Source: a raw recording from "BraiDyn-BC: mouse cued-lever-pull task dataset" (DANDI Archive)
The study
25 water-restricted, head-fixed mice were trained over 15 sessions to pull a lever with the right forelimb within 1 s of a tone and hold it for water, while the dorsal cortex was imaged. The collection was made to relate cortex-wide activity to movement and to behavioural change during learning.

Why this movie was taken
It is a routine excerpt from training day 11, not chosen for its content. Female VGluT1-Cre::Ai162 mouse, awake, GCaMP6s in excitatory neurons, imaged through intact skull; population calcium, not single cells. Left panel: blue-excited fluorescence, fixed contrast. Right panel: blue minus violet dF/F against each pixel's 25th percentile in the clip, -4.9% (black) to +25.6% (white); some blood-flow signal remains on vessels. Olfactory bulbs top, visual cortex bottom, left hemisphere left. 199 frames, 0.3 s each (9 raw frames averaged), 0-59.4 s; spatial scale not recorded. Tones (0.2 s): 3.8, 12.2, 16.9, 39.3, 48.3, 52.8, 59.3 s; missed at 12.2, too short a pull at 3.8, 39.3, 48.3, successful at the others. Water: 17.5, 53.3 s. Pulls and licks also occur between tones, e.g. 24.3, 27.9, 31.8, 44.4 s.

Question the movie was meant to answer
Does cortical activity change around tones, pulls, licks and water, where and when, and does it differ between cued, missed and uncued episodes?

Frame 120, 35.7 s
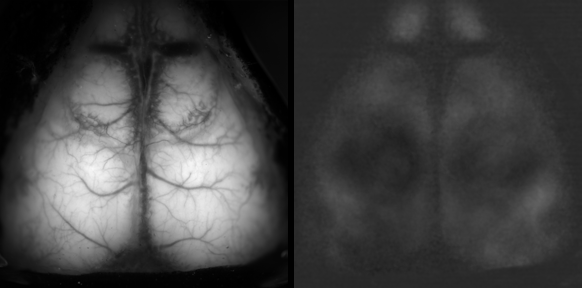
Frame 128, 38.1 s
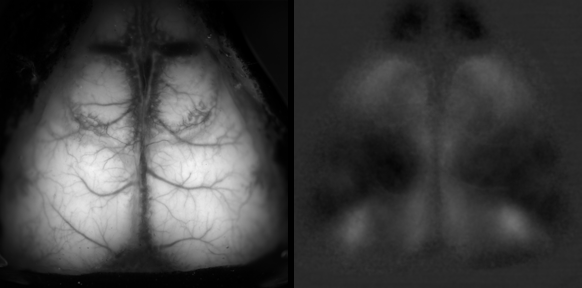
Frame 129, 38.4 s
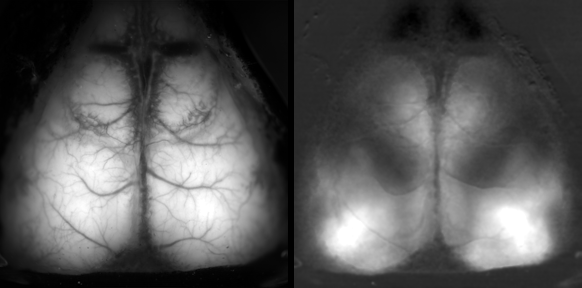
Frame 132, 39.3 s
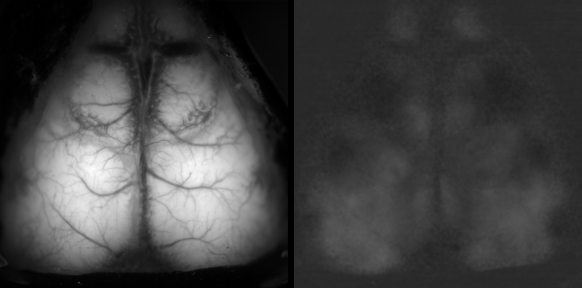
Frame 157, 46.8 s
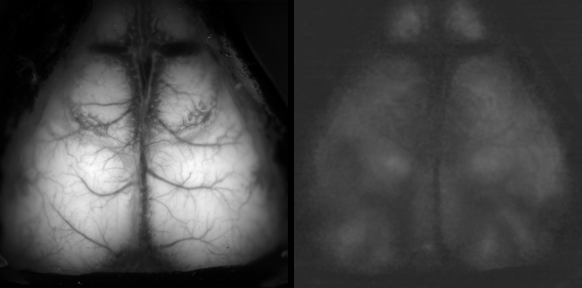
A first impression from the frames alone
Paired posterolateral visual foci are active before the largest visual burst and become its most intense sites. At 37.2 s two compact, mirror-placed foci stand out over quiet limb and frontal cortex. They weaken, return at 38.1 s, and at 38.4 s the posterolateral visual regions containing them are the burst's brightest parts. Similar posterolateral foci are the last residue of the 12.3 s burst (13.5 s), and lateral visual areas recover first before the 14.7 s burst. Inference: a fixed higher-visual or lateral extrastriate site may start these bursts and outlast them. Shared thalamic input arriving first at these areas is the alternative.

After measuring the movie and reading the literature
Mirror-image visual spots precede one big burst
In one mouse, a matching pair of small spots in left and right visual cortex lit up about a second before one large burst, but activity just before 23 of 24 other bursts and this one peaked there only this once, so the spots look more like ordinary two-sided activity than a fixed starting point.

The order of onset within a burst could not be resolved: frames average 0.3 s, and 7 of 24 bursts, including the one in question, rise within a single frame. Cortical area, eye movements and cause are also untested.

What is seen is one clear episode. At 37.2 s two compact spots stand in mirror positions on the left and right visual cortex, about 80 px from the midline. They fade, return at 38.1 s at the same pixels, and the 38.4 s burst is brightest around them. Blue fluorescence alone shows them, so blood-flow subtraction did not create them, and averaging nine raw frames cannot create a pair that lasts four output frames. They rise and fall together (r=0.80, chance below 0.19).

The reader's generalisation is narrower than stated. The residue at 13.5 s is a different pair, 24-32 px away. Across 24 bursts in three registered clips of this mouse, activity in the last frame before the burst peaks at the foci on both sides once, for the 38.4 s burst. The largest increment in the first rising frame is at the foci in 3 of 24, and the highest level in that frame in 2 of 24, making 5 different bursts on any measure. The foci also appear without a large visual burst.

Some results go the other way. The main clip's pre-burst contrast exceeds a time-shifted null (p=0.03), falling to p=0.20 without the 38.4 s burst. One other mouse gives p=0.02 with three bursts at an unregistered site, and one day-8 burst starts at the foci. The two same-mouse clips (p=0.47, 0.92) and two other mice (p=0.49, 0.23) do not. About ten uncorrected tests were run. A preferred, occasional launch site therefore remains possible.

I favour ordinary bilateral ongoing activity. Similarity between mirror points is high medially, dips in mid visual cortex and recovers laterally, clearly in 5 of 6 movies and weakly in the sixth. The nearest paper I opened, PMC6510533, reports largely bilateral ongoing activity in awake mice with an exception in monocular visual cortex. What is left as new is a discrete pair preceding one burst by about 1.2 s. That the foci are binocular visual cortex linked by the corpus callosum is inference; shared subcortical input would look alike. Recording was in darkness, so a visual stimulus is unlikely.

The passages read of the source paper do not report this. Raw 30 Hz frames with eye video and atlas registration would decide it.

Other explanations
1. Fixed higher-visual initiation site: about 8%. For: 38.4 s episode; p=0.03 main clip; bursts at frame 42 (main), 46 (rest) and 197 (day 8) have their first increment within 10 px bilaterally. Against: 19 of 24 bursts meet no measure; not significant in two registered clips. Half-maximum latency is NOT evidence against it: 7 of 24 bursts, including 38.4 s, rise in one frame, making 0.15 s ties an interpolation product; in slower bursts the foci led or lagged by up to about 0.17 s.
2. Shared thalamic or neuromodulatory drive reaching lateral areas first: about 13%. Predicts the same bilateral coherence; not separable here.
3. Eye, whisker, face movement or light leak: about 10%. Untested; no pull or tone falls in 36.0-38.1 s and load-sensor movement is 0.1-0.4, but videos were unavailable. The paper describes darkness and light shielding.
4. Optical, vascular, motion or display artefact: about 3%. Against: blue-only agreement, intermittency, recurrence after registration (r 0.97-0.99).
5. Interictal-like discharge: about 1%. Authors report none of the aberrant events they looked for.

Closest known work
PMC6510533 (opened), nearest: awake-mouse widefield calcium/voltage; ongoing activity is largely bilateral, less so in monocular V1. Same: bilateral ongoing visual activity and a dip in mid visual cortex. Left as new: one discrete paired focus about 1.2 s before a burst, and a second, separate pair; both small observations in one mouse.
PMC5550430 (opened): picrotoxin events start as standing waves in V1 and matched sites in higher areas of one imaged hemisphere. Drug-induced, not bilateral.
PMC5218535 (opened): retinotopy of V1 and neighbours; anatomy only.
PMC7171107 (abstract only): callosal pathway in mouse V1; its activation alone did not drive evoked responses.
PMC12307678 (opened): source dataset.

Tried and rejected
Clipping: right panel clipped in frames 42 and 129; peak re-measured in blue fluorescence.
Averaging and excerpting: nine-frame averaging cannot create paired foci lasting four frames, but it hides burst onset order; the 60 s clip gives only 5 bursts, and the striking episode was picked by eye. The 25th-percentile baseline is per pixel; ring contrast and blue-only signal do not remove that dependence.
Half-maximum latency: withdrawn as an argument against leading, because one-frame rises give automatic ties.
Single fixed site: rejected for the 13.5 s residue.
Burst-triggered site contrast: significant in main (p=0.03; 0.20 without the 38.4 s burst) and rec_16130748 (p=0.02, 3 bursts), not in the other four movies. An earlier mask gave p=0.15 and 0.83 in the same-mouse clips.
Mirrored-peak scatter: too diffuse. Seed maps: mirror partner in all but rec_16130748, where the best partner was medial, although the exact mirror ROI correlates there too (0.72).
Window-maximum homotopy is inflated by selection; time-shift control 0.05-0.31 against 0.48-0.93, except far-lateral 0.23 in rec_16130986.

